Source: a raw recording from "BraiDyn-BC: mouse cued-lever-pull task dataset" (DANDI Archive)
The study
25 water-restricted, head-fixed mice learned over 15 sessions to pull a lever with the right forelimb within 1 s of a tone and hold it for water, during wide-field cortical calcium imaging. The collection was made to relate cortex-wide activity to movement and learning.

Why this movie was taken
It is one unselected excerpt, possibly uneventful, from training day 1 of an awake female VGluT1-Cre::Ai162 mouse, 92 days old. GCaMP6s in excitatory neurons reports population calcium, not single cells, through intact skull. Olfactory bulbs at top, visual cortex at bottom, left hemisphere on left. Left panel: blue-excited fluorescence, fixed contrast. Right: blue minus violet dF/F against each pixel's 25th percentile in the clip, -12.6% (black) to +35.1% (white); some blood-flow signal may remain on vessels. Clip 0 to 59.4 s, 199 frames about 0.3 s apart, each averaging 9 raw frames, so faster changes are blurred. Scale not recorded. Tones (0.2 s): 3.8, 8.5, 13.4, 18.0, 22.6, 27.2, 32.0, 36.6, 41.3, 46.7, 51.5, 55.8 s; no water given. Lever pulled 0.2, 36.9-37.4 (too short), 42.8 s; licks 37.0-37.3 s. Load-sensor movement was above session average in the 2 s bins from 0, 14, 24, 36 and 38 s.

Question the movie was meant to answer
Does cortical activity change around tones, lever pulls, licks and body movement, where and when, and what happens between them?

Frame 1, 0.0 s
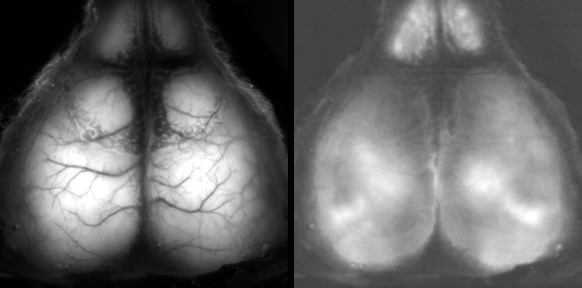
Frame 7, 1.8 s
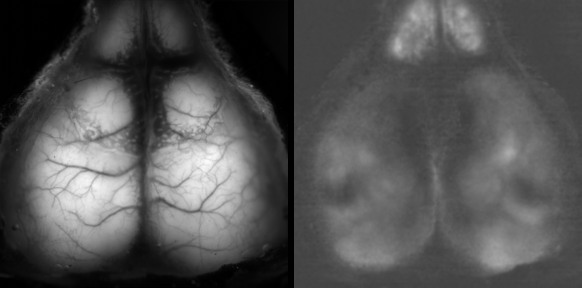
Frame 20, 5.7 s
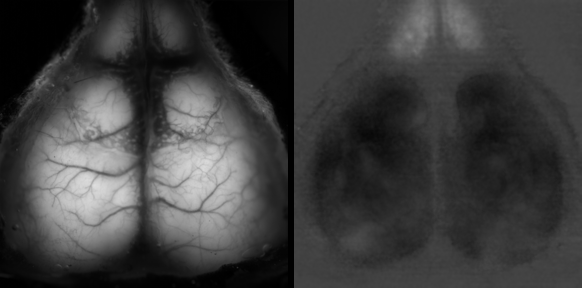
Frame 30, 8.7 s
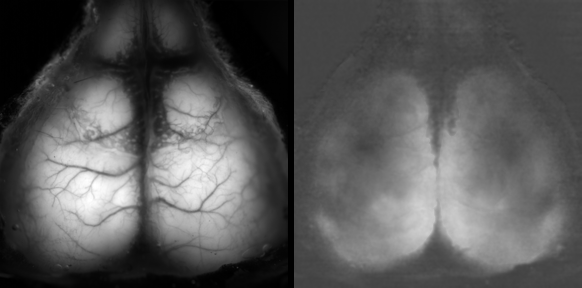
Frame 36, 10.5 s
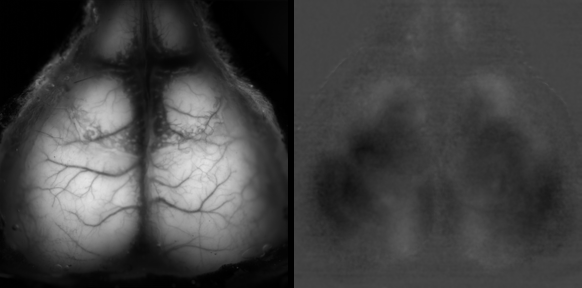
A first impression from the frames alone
Bulb activity tracks body movement and carries a blotchy, spot-like pattern. Seen: the bulbs are strongly raised at 0.0, 15-16, 25-26.7 and 38-39.6 s, in all movement-linked states, and largely quiet during many cortical cycles. When raised they break into small bright blotches rather than a smooth glow. Notes give r = 0.83 with the load sensor in 2 s bins and a lag behind parietal cortex. Established: bulb output neurons are shaped by sniffing. Inference: the blotches could be groups of glomeruli or output-neuron dendrites driven by an ambient or self-generated odour, so the pattern could tell sniffing of a constant odour (same blotches each time) from a new odour or a general arousal signal.

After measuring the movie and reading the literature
Spotty olfactory bulb activity during body movement
When these head-fixed mice move, both olfactory bulbs light up in a largely repeatable pattern of small spots, perhaps because they sniff harder (sniffing was not measured), and a few spots also brighten and fade separately, often together in the two bulbs, although no smell was delivered.

No airflow, true violet images or pupil trace were available, so what drives the bulb here is untested.

The observation holds. Both bulbs rise together (r=0.99) in 4 of 4 listed bouts, and also near 4.5 and 32.4 s when the load sensor is low. The bulb mean follows load at r=0.82 and trails parietal cortex by about 0.6 s. All 5 awake clips show the movement relation (0.66-0.82), but in 2 of 5, both of one mouse, it largely disappears once cortical signal is removed. Movement tracking is general; bulb-specific tracking is not.

The blotches are real structure. They repeat within bouts (0.97-0.99), survive removal of resting brightness, and appear in uncorrected blue, where they do not follow brightness texture; shifts are at most 0.12 px. The map returns after 21 days (r=0.90) and between sessions of a second mouse (0.88), 2 of 2 testable. Nine-frame averaging can merge sniffs but not create spots. The subtraction and damping raise texture correlation in the corrected panel, yet raw blue gives the same bout relations. A one-minute excerpt limits how general the bout differences are.

Are the blotches the same each time? Mostly. Bouts at 0, 25 and 38 s share a map (0.85-0.92); 4.5 and 15 s share another (0.81) and match the first less (0.36-0.62). One left spot makes much of the difference: low at first, peaking near 5 s, fading after 20 s, nearly unrelated to the bulb mean. Its partner lies in the right bulb. After detrending, the strongest left and right spots co-vary in 4 of 5 awake clips (0.45-0.76, p=0.006, the floor), not in the fifth (-0.04), nor under anaesthesia. Against a special claim: pairs are not clean mirrors, cortex shows local fluctuations of similar prominence, and all bout maps keep r of at least 0.54 before edge erosion.

The likeliest account is stronger sniffing with movement, exciting fixed sensitive glomerular zones (inference), with arousal contributing. Separate spots could report odour, local state or residual blood flow.

Much is known. The source paper says bulb activity follows pupil dilation around pulls. Sniff bursts in clean air raise whole-bulb output-neuron fluorescence (PMC3610170), and awake glomeruli hold a stable, airflow- and acetylcholine-dependent map (PMC13116878). Not found in print: the through-bone movement map kept across sessions, and separate spots paired across bulbs.

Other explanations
1. Central arousal or neuromodulatory gain without airflow: about 0.25 as main driver. For: source paper says bulb traces follow pupil dilation; bulb lags cortex; cholinergic input supports glomerular activity (PMC13116878). Against: one gain does not make separate spots. Can coexist with sniffing.
2. Vessel or bone texture, or blood flow: about 0.05 for the blotches, not excluded for slow broad residuals. For: corrected maps correlate 0.58-0.72 with brightness texture before edge erosion, partly from dim-pixel damping; the estimated violet signal is anticorrelated with the separate spot (-0.72). Against: raw blue lacks the texture, partials stay high, maps change between bouts.
3. Image motion: under 0.03 for the spots. For: shift r=0.54 with bulb mean. Against: at most 0.12 px; map versus brightness gradient 0.00 to 0.20.
4. Tone response: mean change after 12 tones +1.3%, circular p=0.11; not supported, though the 14 and 4.5 s rises follow tones and a tone-triggered sniff on some trials is possible.
5. Separate spots: ambient or self-produced odour about 0.35; slow local state, adaptation, inhibition or residual blood flow otherwise. Cross-bulb pairing favours a shared input, but fails in 1 of 5 awake clips and the pairs are not clean mirror images.

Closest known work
PMC3610170 (opened by passages), the nearest: wide-field GCaMP2 in mitral/tufted cells, head-fixed awake mice; sniff bursts raise whole-bulb fluorescence even in clean air, with focal glomerular responses on top. Same: global rise of output neurons without odour. Differs: sniffing measured, odours given, no movement sensor or cortex.
PMC13116878 (opened by passages): awake resting glomeruli carry an uneven map stable over days to weeks, sustained by endogenous and airflow-driven sensory spiking and cholinergic input, changed by anaesthesia. Same: stable spot-like map. Differs: steady levels with a FRET calcium sensor under a cranial window, not movement-linked changes.
PMC7378796 (opened by passages): sniff-locking of bulb inputs and output neurons, awake and anaesthetised.
PMC12307678 (opened): bulb follows pupil around pulls.
PMC6306510, PMC6003246 (opening only): rapid sniffing mimics higher odour concentration; sniff bouts are coupled to movement.
Left as new: the map seen through bone with movement across sessions, and separately varying spots paired across bulbs in 4 of 5 awake clips.

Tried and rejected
Tone-locked bulb response: not significant. Motion and brightness texture as the source of spots: rejected. One fixed map with one gain: insufficient, 38% of fine variance here, but up to 72% in another clip (rec_16131073). Slow drift as the source of cross-bulb pairing: rejected in 4 of 5 awake clips. Separate spots peculiar to the bulb: not supported by the cortical control. Active map kept under anaesthesia: not found (r=0.49, partial -0.07), but the view is shifted about 18 px and cuts off front bulb. Same separate spots across days: nearby, not the same positions. Violet by subtraction is rough. Finer lag to movement not measurable with 2 s bins.

